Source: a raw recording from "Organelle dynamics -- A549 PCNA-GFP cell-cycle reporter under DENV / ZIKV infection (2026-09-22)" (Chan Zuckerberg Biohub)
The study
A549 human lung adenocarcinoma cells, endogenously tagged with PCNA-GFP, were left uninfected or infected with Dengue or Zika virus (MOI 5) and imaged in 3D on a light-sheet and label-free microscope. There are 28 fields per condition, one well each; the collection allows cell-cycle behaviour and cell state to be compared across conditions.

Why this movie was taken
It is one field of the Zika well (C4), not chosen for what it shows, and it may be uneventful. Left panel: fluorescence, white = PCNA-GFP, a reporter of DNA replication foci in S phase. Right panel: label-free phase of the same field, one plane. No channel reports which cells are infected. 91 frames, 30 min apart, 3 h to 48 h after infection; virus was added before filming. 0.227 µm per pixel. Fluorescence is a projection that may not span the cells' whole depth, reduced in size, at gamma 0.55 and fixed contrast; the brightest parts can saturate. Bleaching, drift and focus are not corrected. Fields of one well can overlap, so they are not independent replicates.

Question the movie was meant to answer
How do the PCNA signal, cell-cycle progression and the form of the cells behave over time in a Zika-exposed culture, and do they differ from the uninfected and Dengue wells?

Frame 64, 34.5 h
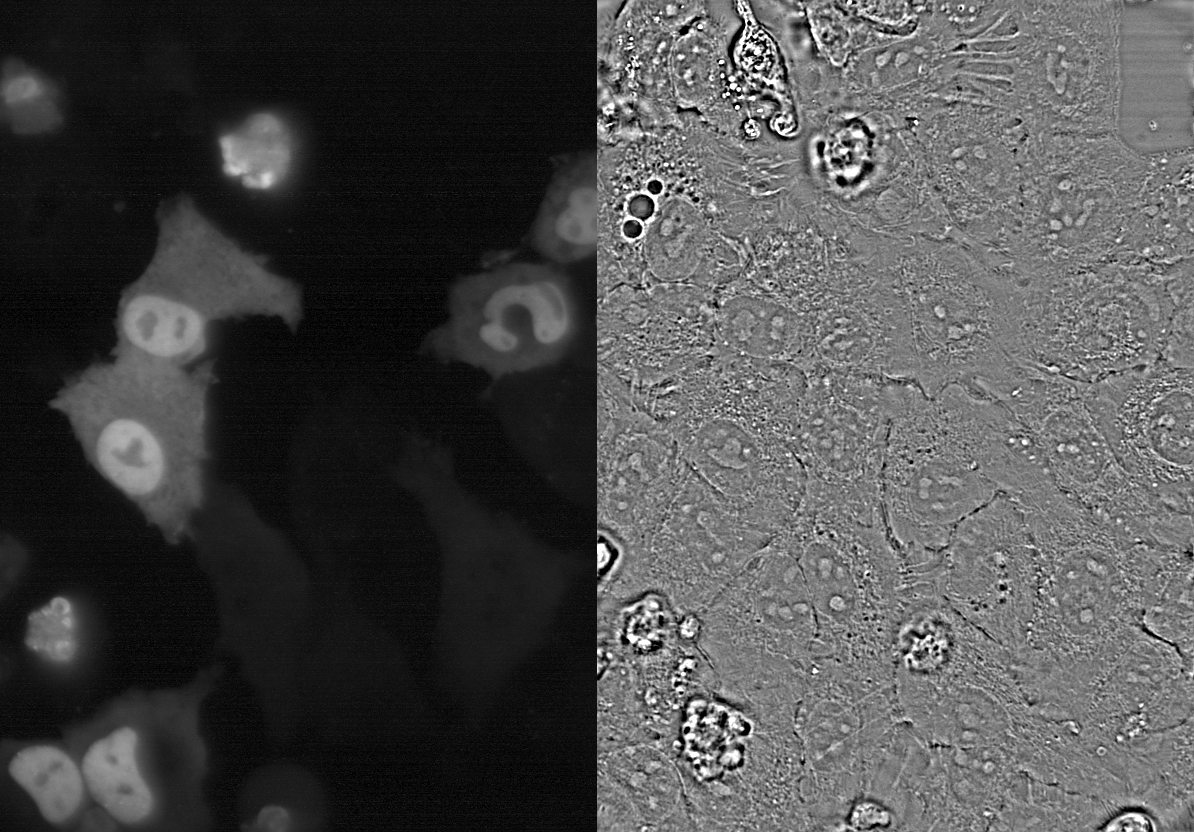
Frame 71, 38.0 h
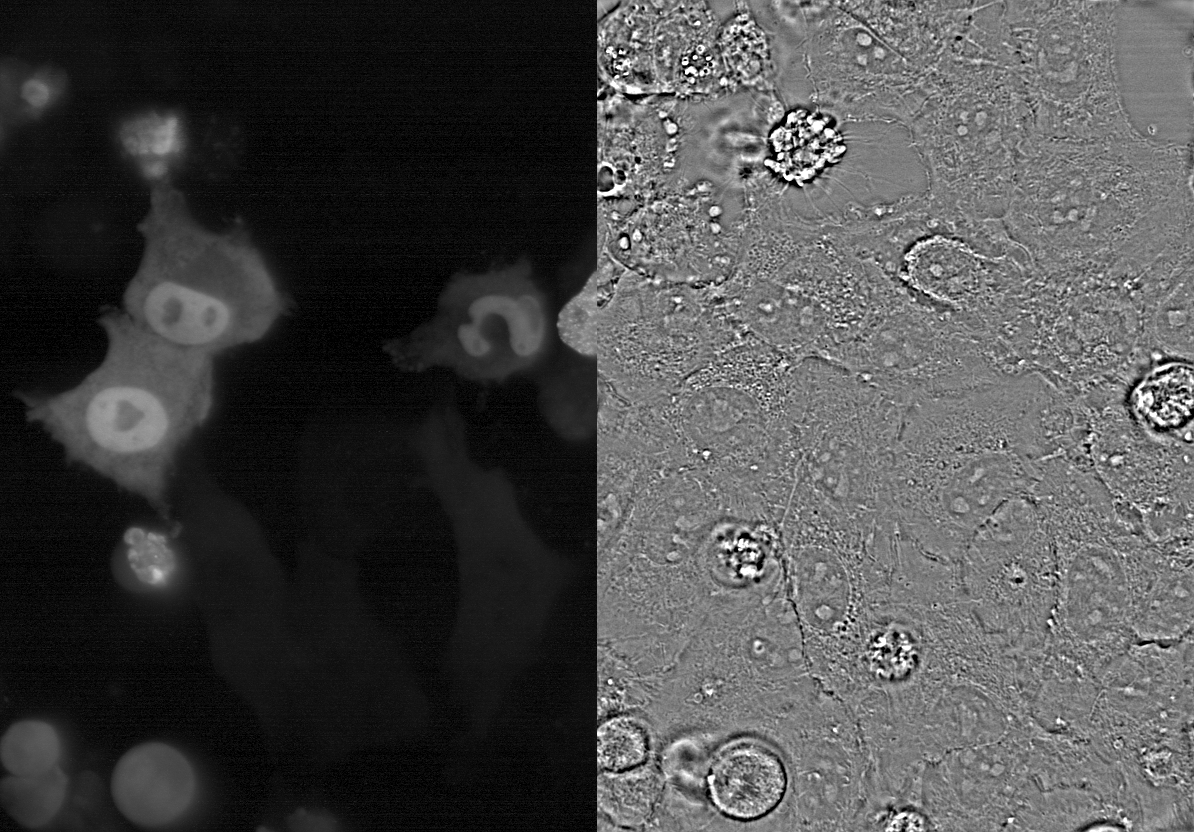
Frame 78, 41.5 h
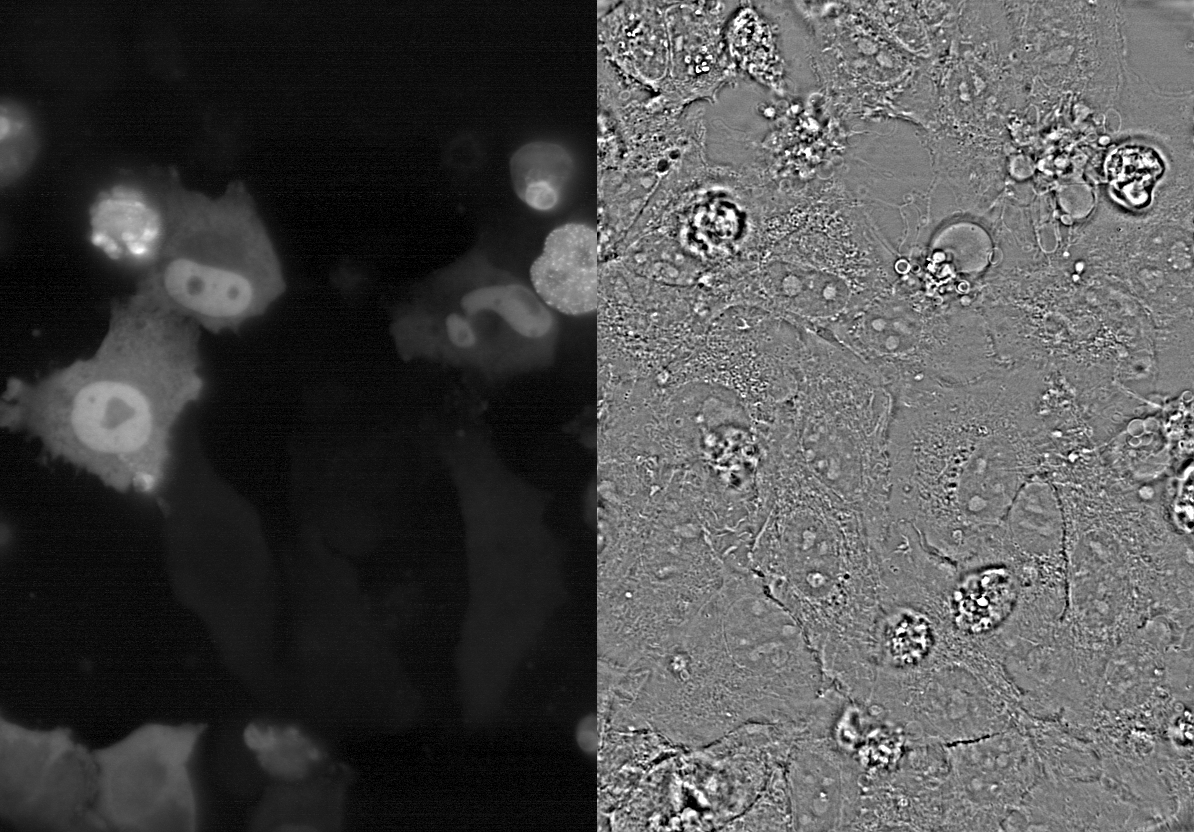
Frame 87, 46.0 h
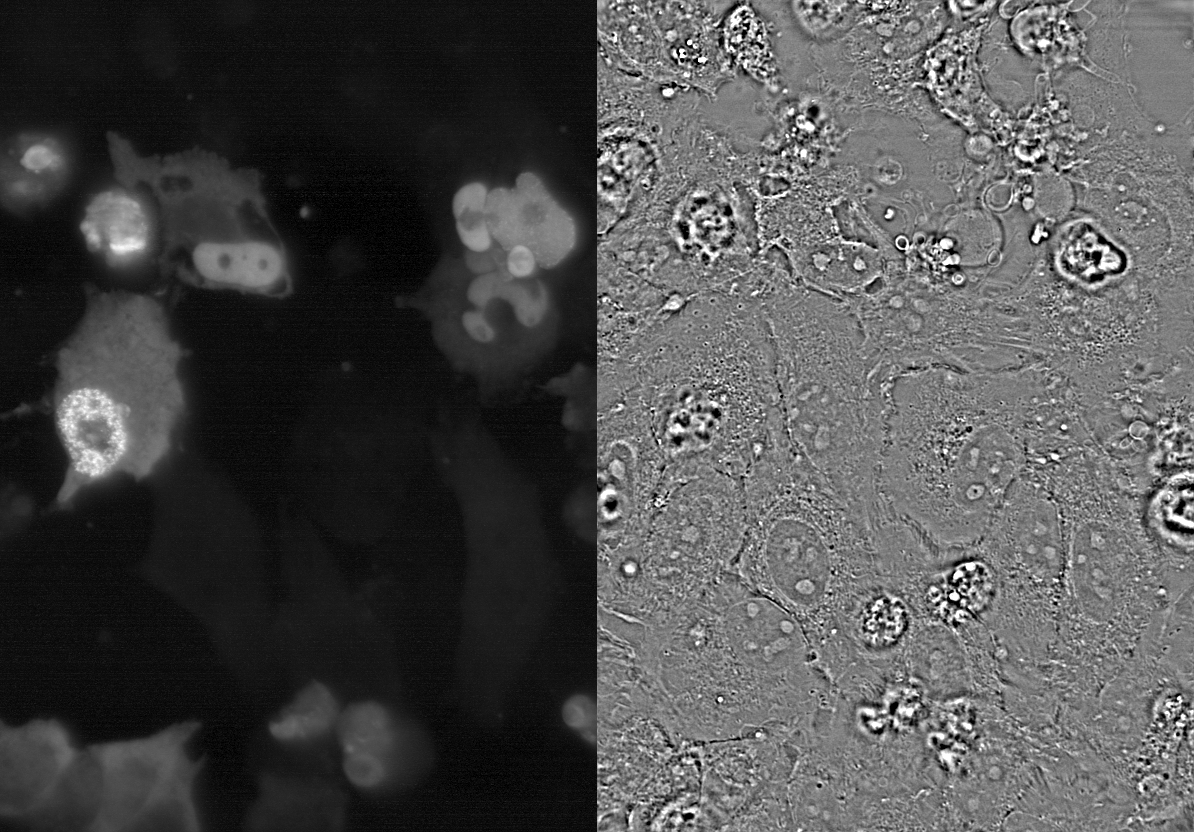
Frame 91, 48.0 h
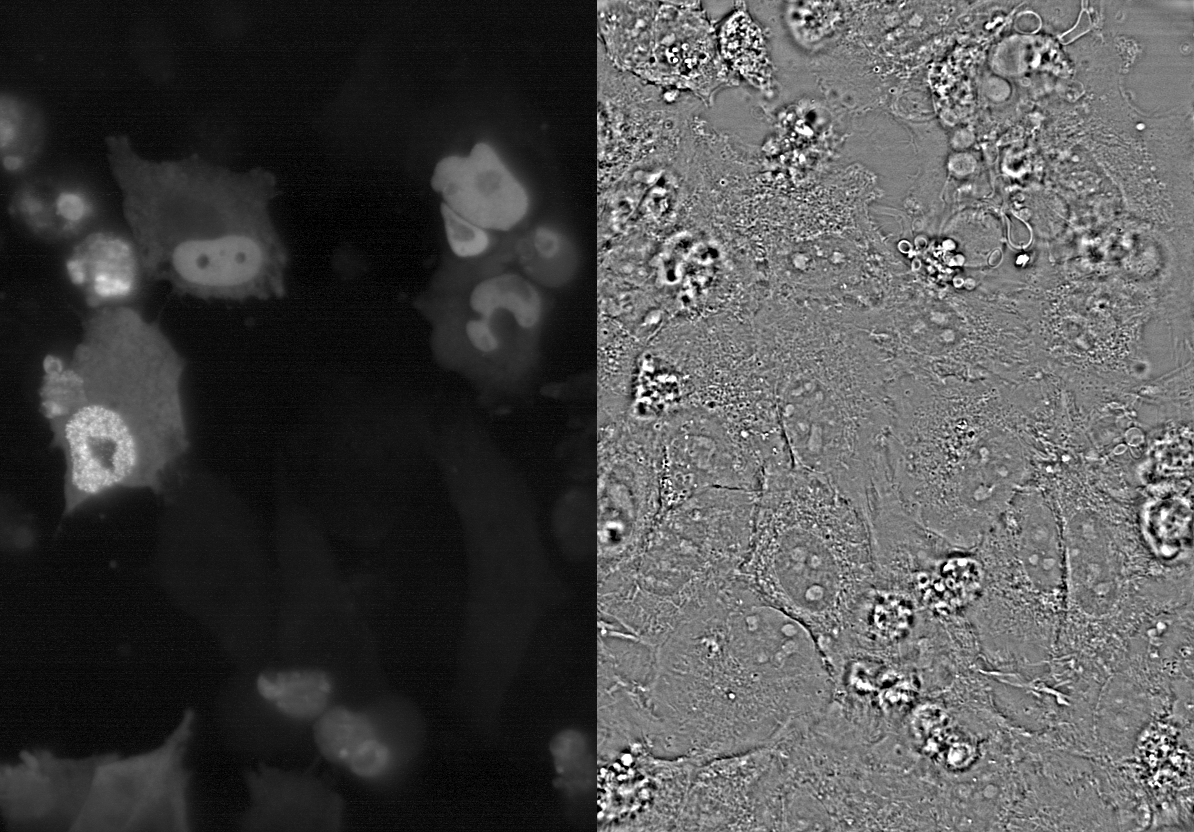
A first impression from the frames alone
Daughter nuclei stay poorer in PCNA than their cytoplasm for 9-10 h after division. Seen: after division at 38-39 h the cells re-spread, but their nuclear regions remain darker than the cytoplasm to 48 h. The daughters born at 14.5 and 17.5 h regained nuclear PCNA within about an hour or a few hours. Their own mothers, born at 7 h, were also slow to re-accumulate it, but did recover and later replicated. Established: PCNA is normally nuclear in interphase, needing import and a sealed envelope. Inference: failed import, leaky envelopes, or a lineage-specific low-import G1 that has become extreme. A viral effect on nuclear transport is possible, and the notes record a similar pair in another Zika field.

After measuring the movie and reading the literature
Weak nuclear PCNA after three late divisions
After three slow, late divisions in a Zika-exposed well, rounded nucleus-like zones in the new cells held less of the replication protein PCNA than the surrounding cell, but only two of the six zones could be shown to be nuclei, so the claimed 9-10 hours of shortage is not established.

The decisive test, proving that the dark areas are nuclei, failed in the main movie: 0 of 4 daughters have identifiable nucleoli. There is no DNA, lamin, import or infection marker, so cause and mechanism are untested.

PCNA leaves the nucleus at mitosis and is re-imported as daughter nuclei form. Two sister cells in this Zika-exposed field, born at 7 h, divided again at about 38 and 39 h after mitoses of about 2.5 and 3 h, against about 1 h in an uninfected division. All four daughters then show smooth, round zones at 0.48-0.83 of cytoplasmic PCNA, though the first frames of three read 1.05-1.13. Only two daughters could be followed beyond 8 h, and both stayed low. From about 2.5 h the best-visible one contains two dark areas, and her mother already had a dark zone beside her nucleus before mitosis. Nucleus and zone can therefore be confused.

Zika field 0034 is the better case. A cell dividing at 35 h gives two daughters with visible nucleoli; 2 of 2 nuclei are below cytoplasm (0.70-0.86) at about 1 h. The two daughters of one uninfected division measured alike read 1.1-1.3, reaching 1.6-1.9 by 6.8 h. Later in 0034 a dark zone separates from the nucleoli, confirming that zone and nucleus are distinct. The traced nucleus nevertheless averaged below cytoplasm in 7 of 9 frames, with readings of 0.81 at 10.2 h and 1.11 at 13.2 h and very wide region-to-region scatter, so lasting weak enrichment is neither shown nor excluded.

Against a general viral effect: a 21 h Zika division refilled at once, a 14.5 h one likewise, and the parents of these very cells, born at 7 h, were already slow (0.97 at 3.8 h), which points to lineage. Two uninfected, non-dividing cells had apparently dark nuclei. Dengue gave no usable division.

The projection could have produced part of this: it adds cytoplasm above, below and around a nucleus, and ratios shift with disc position. It does not easily explain why control daughters in the same projection read above 1.

What stands is narrow: 3 of 3 late Zika-well divisions found show PCNA-poor zones after slow mitosis; 2 of 6 daughters have identified nuclei with weak early PCNA. The nearest paper opened, PMC7354628, shows Zika protease altering nucleoporins; post-mitotic PCNA refilling was not in the passages read. The 3D stacks and virtual nuclear stain of the archive would settle what the zones are.

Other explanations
Prolonged true exclusion for ~9 h (failed import, leaky envelope, viral pore damage): for - 2 of 2 long-followed main daughters stay below 0.85, and 0034 is never clearly enriched; against - nucleus unidentified in the main movie, other nuclei in the field stay bright. ~0.2.
Lineage-specific weak import: for - the two main-movie late divisions are of sister cells whose 7 h birth was also followed by slow refilling (0.97 at 3.8 h), before infection would be far advanced; against - 0034 has a similar case, kinship unknown. ~0.15.
Projection/thickness alone: for - ratios depend strongly on disc position, first frames read 1.05-1.13, crowded cells; against - crowded control daughters in the same projection read above 1. ~0.1.
Low-PCNA arrest after prolonged mitosis: for - 2-3 h mitoses; against - the cytoplasm still holds abundant PCNA. ~0.05.

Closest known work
Nearest opened: PMC7354628 (passages): Zika/dengue NS2B3 protease alters nucleoporins in infected Huh-7 cells. Same viruses and a possible route to poor import; differs in being fixed cells, with no PCNA and no post-mitotic refilling in the passages read. Left as new, if real: live nuclear PCNA refilling after late divisions, seen with identified nuclei in only 2 daughters.
PMC5915449 (passages): perinuclear Zika replication factories from 12 h in Vero cells; resembles the juxtanuclear zone, but no PCNA and no mitosis.
PMC5303270 (passages): supernumerary centriolar foci, multipolar and mispositioned spindles after Zika (and foci after dengue); fits slow mitosis, nothing on refilling in the passages read.
Abstract only: PMC5180086 (Zika mitotic abnormalities), PMC9168989 (SARS-CoV-2 M and PCNA relocation), PMC13288816 (Zika and karyopherin alpha6), PMC4946878 (arrest after prolonged mitosis).

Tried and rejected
Gamma and saturation: rejected by linearising. Bleaching: should not selectively lower a within-cell ratio (inference). Dark nuclei in controls: 0099, a reticulate vacuolated cell (0.56 at f19, 0.89 at f43); 0008, a flat cell (0.51 at f58, 1.16 at f50); neither followed an observed division, so they show only that the look is not exclusive to virus. Juxtanuclear zone: uninfected 1.04, 0.93, 0.97 (inconclusive); 7 h daughter 0.80, 0.83, 0.89. Phase nucleoli for the main-movie nuclei: failed. Missing and not possible here: 3D stacks, DNA or lamin label, import reporter, infection stain. Not done: automated N/C for every division in all wells, blind ROI placement, test for field overlap, late divisions in 0149 and dengue at full frame rate.

